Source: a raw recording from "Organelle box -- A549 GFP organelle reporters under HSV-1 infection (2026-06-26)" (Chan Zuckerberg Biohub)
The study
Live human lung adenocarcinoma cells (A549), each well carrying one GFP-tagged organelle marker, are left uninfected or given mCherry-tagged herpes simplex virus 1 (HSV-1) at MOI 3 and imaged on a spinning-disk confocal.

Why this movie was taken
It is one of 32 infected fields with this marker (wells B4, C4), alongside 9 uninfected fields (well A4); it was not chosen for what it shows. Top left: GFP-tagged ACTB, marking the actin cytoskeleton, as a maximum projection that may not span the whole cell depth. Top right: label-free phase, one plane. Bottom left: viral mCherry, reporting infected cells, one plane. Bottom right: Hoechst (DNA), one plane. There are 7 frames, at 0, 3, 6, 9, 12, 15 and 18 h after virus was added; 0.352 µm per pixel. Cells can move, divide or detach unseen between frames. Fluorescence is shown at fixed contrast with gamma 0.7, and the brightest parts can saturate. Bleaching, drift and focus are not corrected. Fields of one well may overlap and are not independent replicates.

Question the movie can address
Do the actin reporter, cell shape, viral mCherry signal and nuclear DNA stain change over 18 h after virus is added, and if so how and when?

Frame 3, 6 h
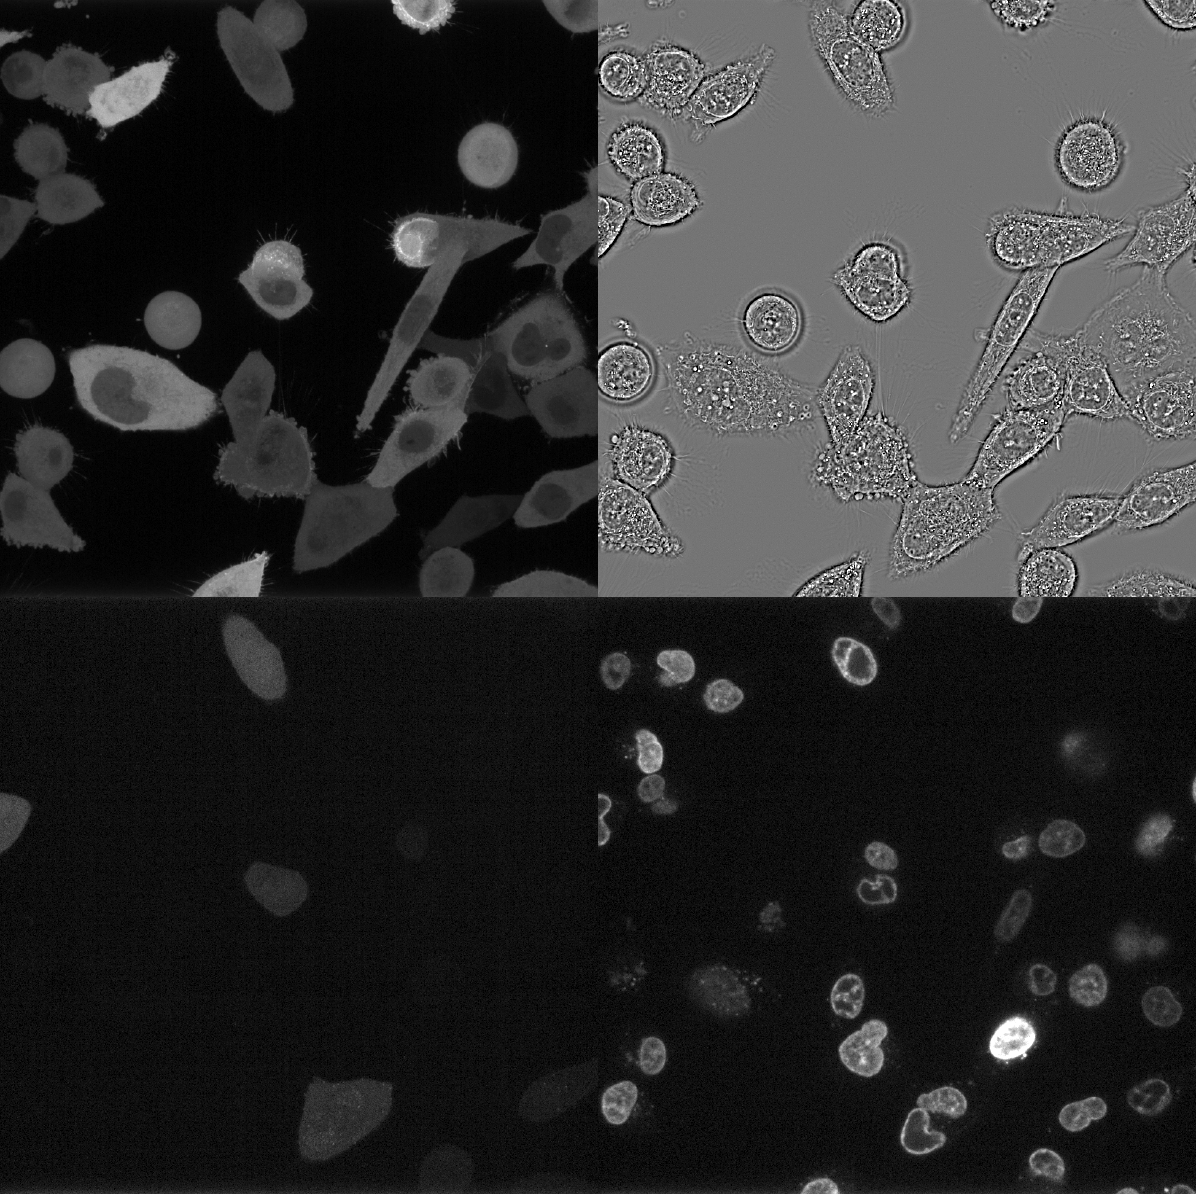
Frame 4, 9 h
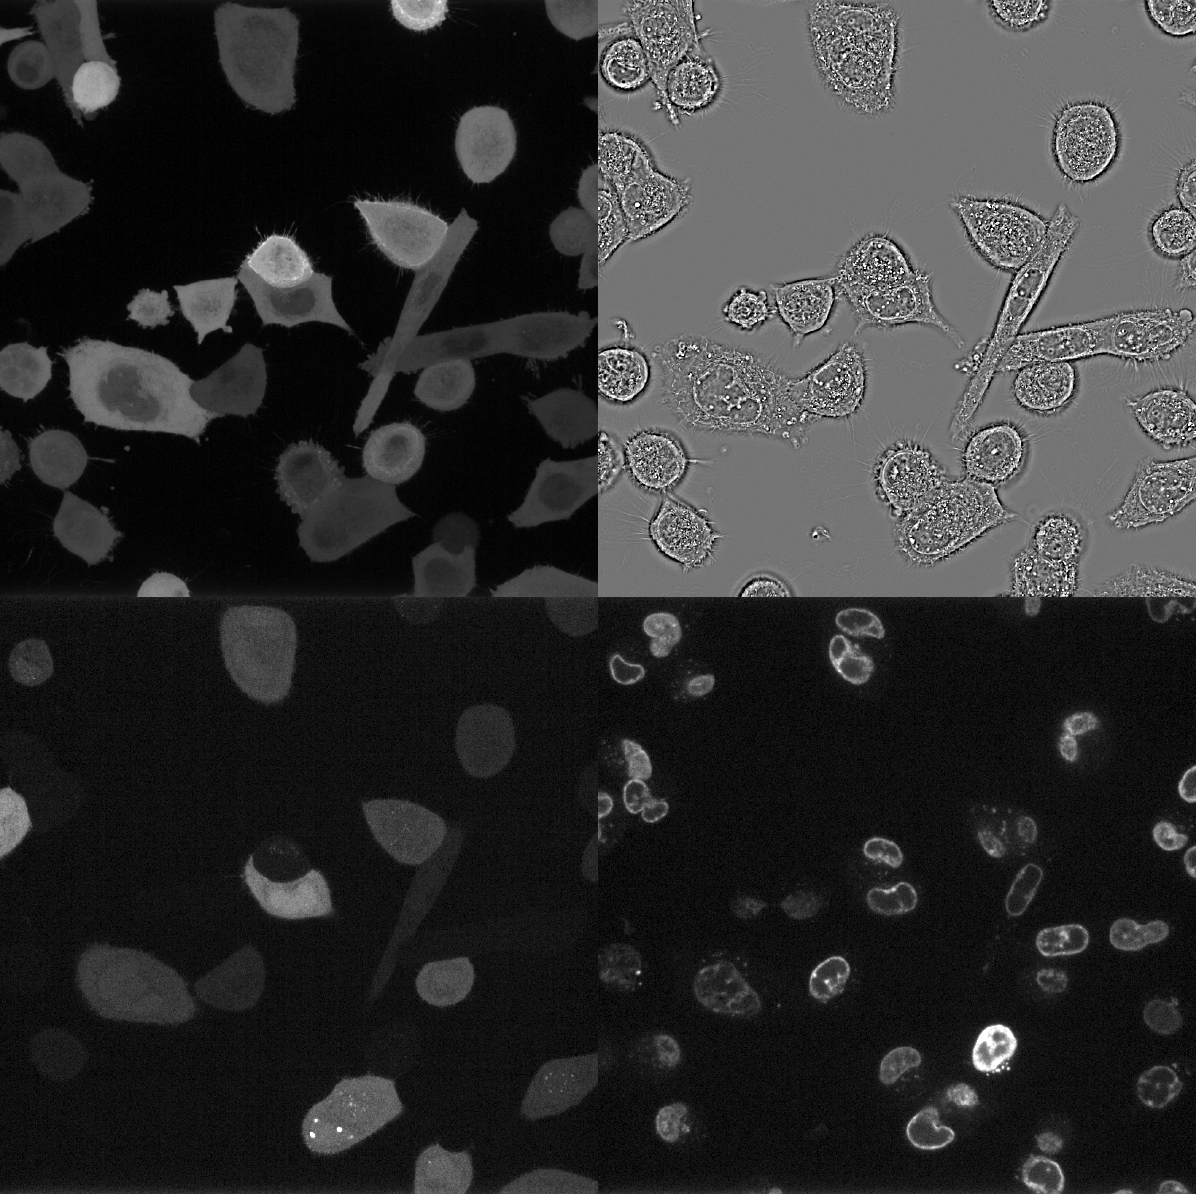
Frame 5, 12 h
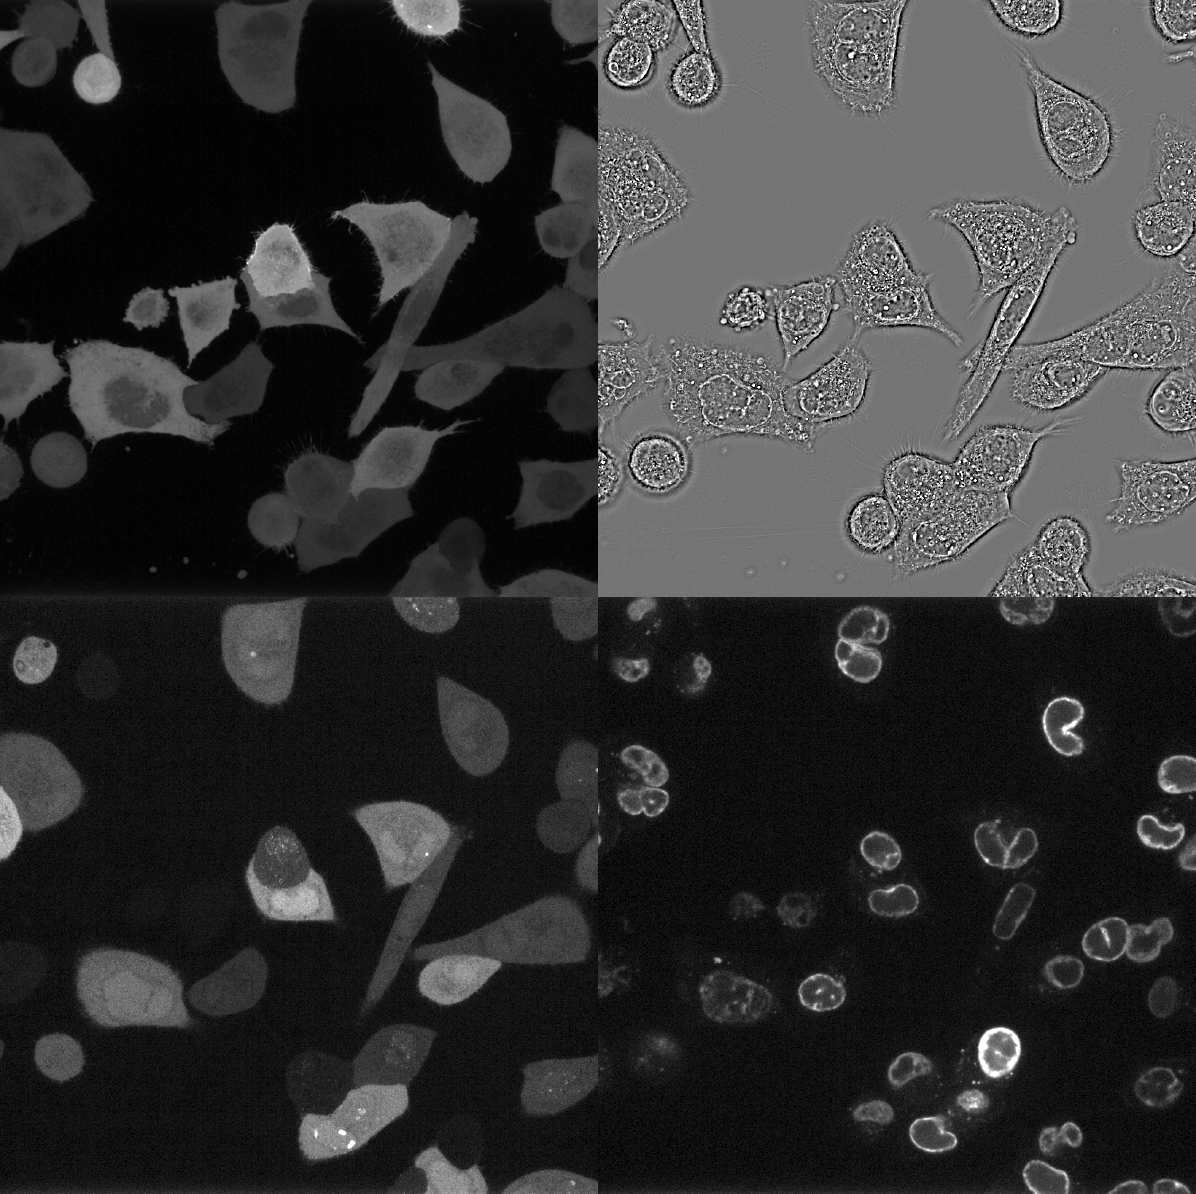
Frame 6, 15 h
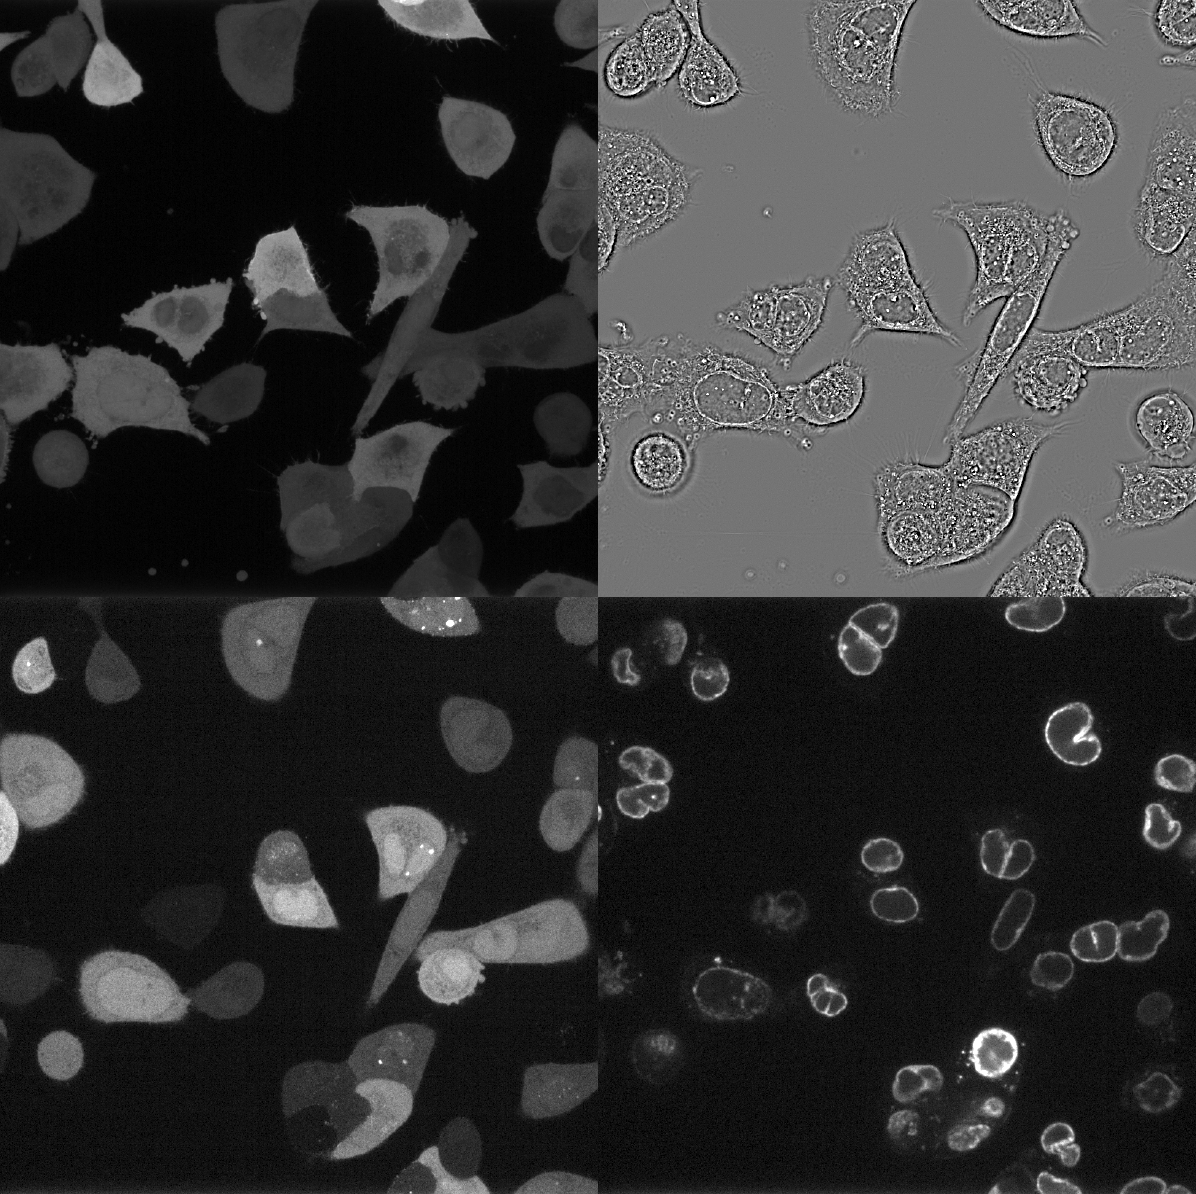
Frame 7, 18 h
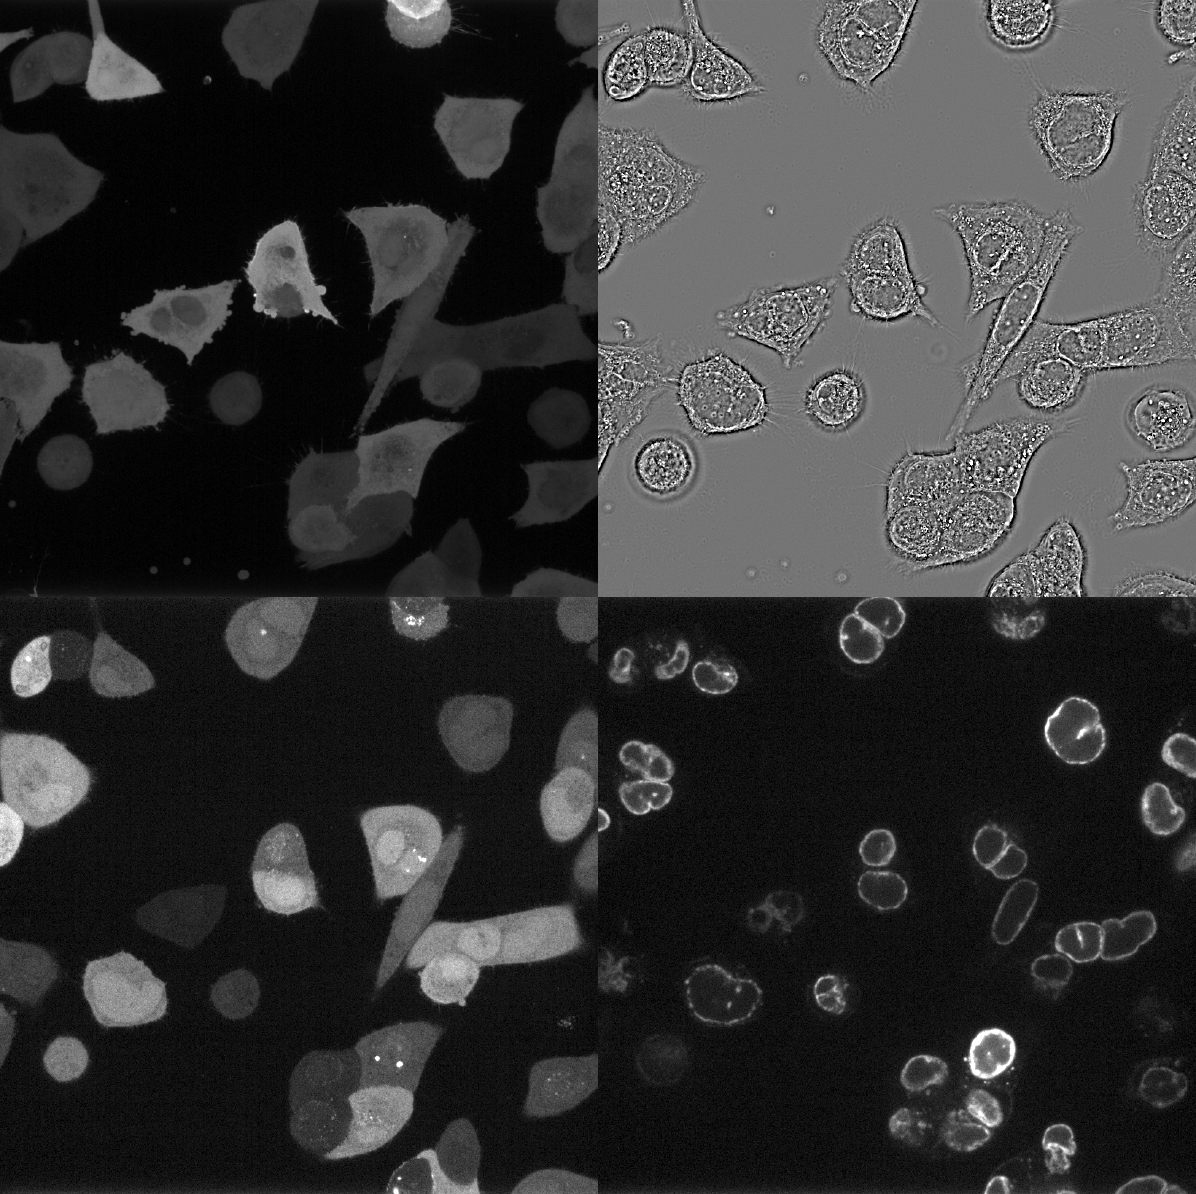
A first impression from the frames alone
A spread infected cell abruptly loses nuclear exclusion of GFP-ACTB between 12 and 15 h. Seen: the nucleus is darker than the cytoplasm in GFP-ACTB from 0 to 12 h, then matches it at 15 and 18 h. Earlier measurement gave nuclear signal up by about half and cytoplasmic signal down. At 15 h the cell is still spread, and it compacts only at 18 h, so thickening cytoplasm over the nucleus is not an obvious cause. mCherry was already enriched in this nucleus at 12 h, and its Hoechst is a thin peripheral rim. My earlier notes record the same change in two flat cells of another infected field and its absence in uninfected nuclei. Known: nuclear envelope impairment is reported late in HSV-1 infection (PMC6584977). Inference: either a late permeability switch lets actin equilibrate, or actin import, export or nuclear retention changes. Because mCherry stays enriched, a leak would also require the viral protein to be bound inside the nucleus. Maximum projection is the main weakness.

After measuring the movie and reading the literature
Some infected nuclei suddenly fill with tagged actin
In 3 of 21 flat herpes-infected lung cells with clearly dark nuclei, tagged actin was kept out of the nucleus for hours and then, within one 3-hour interval, became as bright inside it as outside, while about 10 of the 21 seemed to keep their nuclei dark.

A healthy nucleus in this cell line keeps most GFP-tagged actin out. In two uninfected fields the median nuclear/cytoplasmic ratio is about 0.5-0.6, and none of 121 dark-start frame pairs reached parity. Some dim or very bright uninfected cells do sit near parity, so only a change from dark to equal is informative.

The reported cell changes in that way. Its ratio is 0.38-0.54 until 12 h and 1.03 at 15 h; the nucleus brightens by about half while the cytoplasm dims by about a fifth. It is still spread and unsaturated. Two flat cells of B_4_11 do the same: 0.43->0.98 and 0.54->1.06.

The maximum projection could have produced this if cytoplasm had covered the nucleus. I think that unlikely. After the switch, fine GFP texture matches the single-plane mCherry in 6 of 7 frames, and in both B_4_11 cells a thin dark rim separates bright nucleus from bright cytoplasm, which was absent before. Not every test agrees: the main cell has no clear rim, and one B_4_11 frame lacks the texture match. Optical sections were not available.

It is not the rule. Of 21 flat infected nuclei that were dark at 6-12 h, 3 switched clearly and 2 more weakly, the latter in the other well; about 10 still looked dark at 18 h by eye. Most infected cells round up and cannot be scored, so this is no incidence for the infection as a whole. In the 3 clear cells, all from one well, parity is first seen two frames after mCherry: a hint and not a clock.

The cause is untested. A late failure of the nuclear barrier is my leading inference (about 50%): the protein spreads evenly and stops near parity, mCherry is largely retained, and electron microscopy has shown dilated pores and envelope gaps in HSV-1 infection (PMC6584977). Changed actin transport or retention (25%) and cleavage freeing GFP (15%) remain open. Nuclear enlargement does not help, because it exceeded the earlier trend in only one of three cells. The idea that mCherry must be bound in the nucleus is unnecessary.

The record reports none of this. A parvovirus is known to raise envelope permeability (PMC9773396). I found no live, per-cell version for actin in HSV-1 infection, but a directly relevant 2008 paper on pore gating could not be opened. The archive's stacks, the remaining infected fields and an inert size marker would decide it.

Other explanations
1. Altered actin import, export or retention with an intact barrier: about 25%. For: actin shuttles (established knowledge); ratios reach 1.10-1.16 in B_4_11. Against: even filling, stop near 1. Untested.
2. Reporter cleavage releasing a GFP-sized piece that crosses normal pores: about 15%. Consistent with parity; untested. Bright cells with nuclear signal at or above cytoplasm exist without infection, so the reporter is not identical in all cells.
3. Cytoplasm over the nucleus in the maximum projection: about 7% for the three clear cells. Against: cytoplasm dims, cells remain spread, texture turns positive in 6 of 7 switched frames, rim in both B_4_11 cells. For: main cell lacks the rim and the right cell's first switched frame lacks the texture match. It is a strong explanation for rounded cells: some re-spread with a dark nucleus (cells 3, 7, 13, by position).
4. Bleaching, contrast, saturation, linking: under 2%. Field-median GFP falls slowly (main 127->121, B_4_11 158->148 from 12 to 15 h); none would raise nuclear signal.
5. Mitosis: under 2%; a nuclear outline persists to 18 h.

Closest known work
PMC6584977 (opened, passages), nearest: HSV-1 dilates nuclear pores and impairs the envelope with help from Us3, by EM and fixed confocal in Vero cells. Same virus and a plausible cause. In the passages read there is no live reporter, no actin redistribution (actin is a blot loading control) and no per-cell timing. Left as new: the live per-cell change of a cytoplasmic reporter, within 3 h and in a minority of cells.
PMC9773396 (opened, passages): canine parvovirus raises envelope permeability to EGFP by FLIP at 24 h. Similar idea; different virus, small diffusing probe, one time point.
PMC5378911 (opened, passages): HSV-1 opens channels in marginalised chromatin and enlarges nuclei; not a test of envelope permeability.
PMC2519620 (Hofemeister and O'Hare 2008, nuclear pore composition and gating in HSV-1 cells): NOT available; possibly decisive for novelty or against the leak.
PMC3814971 (parvovirus envelope breakdown) and PMC4999551 (HCMV nuclear F-actin): openings only.

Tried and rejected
Automated linking: 10 infected 'jumps'. 2 are the B_4_11 switches; 7 start at 0-3 h, when cells retract and links are unreliable; 1 (C_4_14 548,306, 12-15 h, 0.64->0.97) is a cell whose cytoplasm hollows out, with nuclear GFP only 100->112. The method missed the main cell, so it recovers 2 of 3 known switches. From 6 h on: 3 jumps in 15 infected dark-start pairs, 0 in 84 uninfected.
Uninfected parity does exist without a switch: 14 of 301 nuclear measurements (repeated over time, not cells) with ring signal under 350 exceed 0.9, many in dim cells (ring 56-84), and 17 of 47 brighter ones, all in A_4_5. A ratio near 1 is therefore not itself abnormal; only the change from dark is used.
Bright B_4_11 cells at lower left: excluded, at or above parity from the start.
C_4_10 (380,270): 0.64, 0.82, 0.90, with rim by eye; C_4_14 (80,528): 0.70->0.93. Nuclear GFP rises little (95->109; 98->115) and some masks fail, so supporting only.
Main (454,373): looks like a switch, but the cell rounds and its mask merges with a neighbour; rejected.

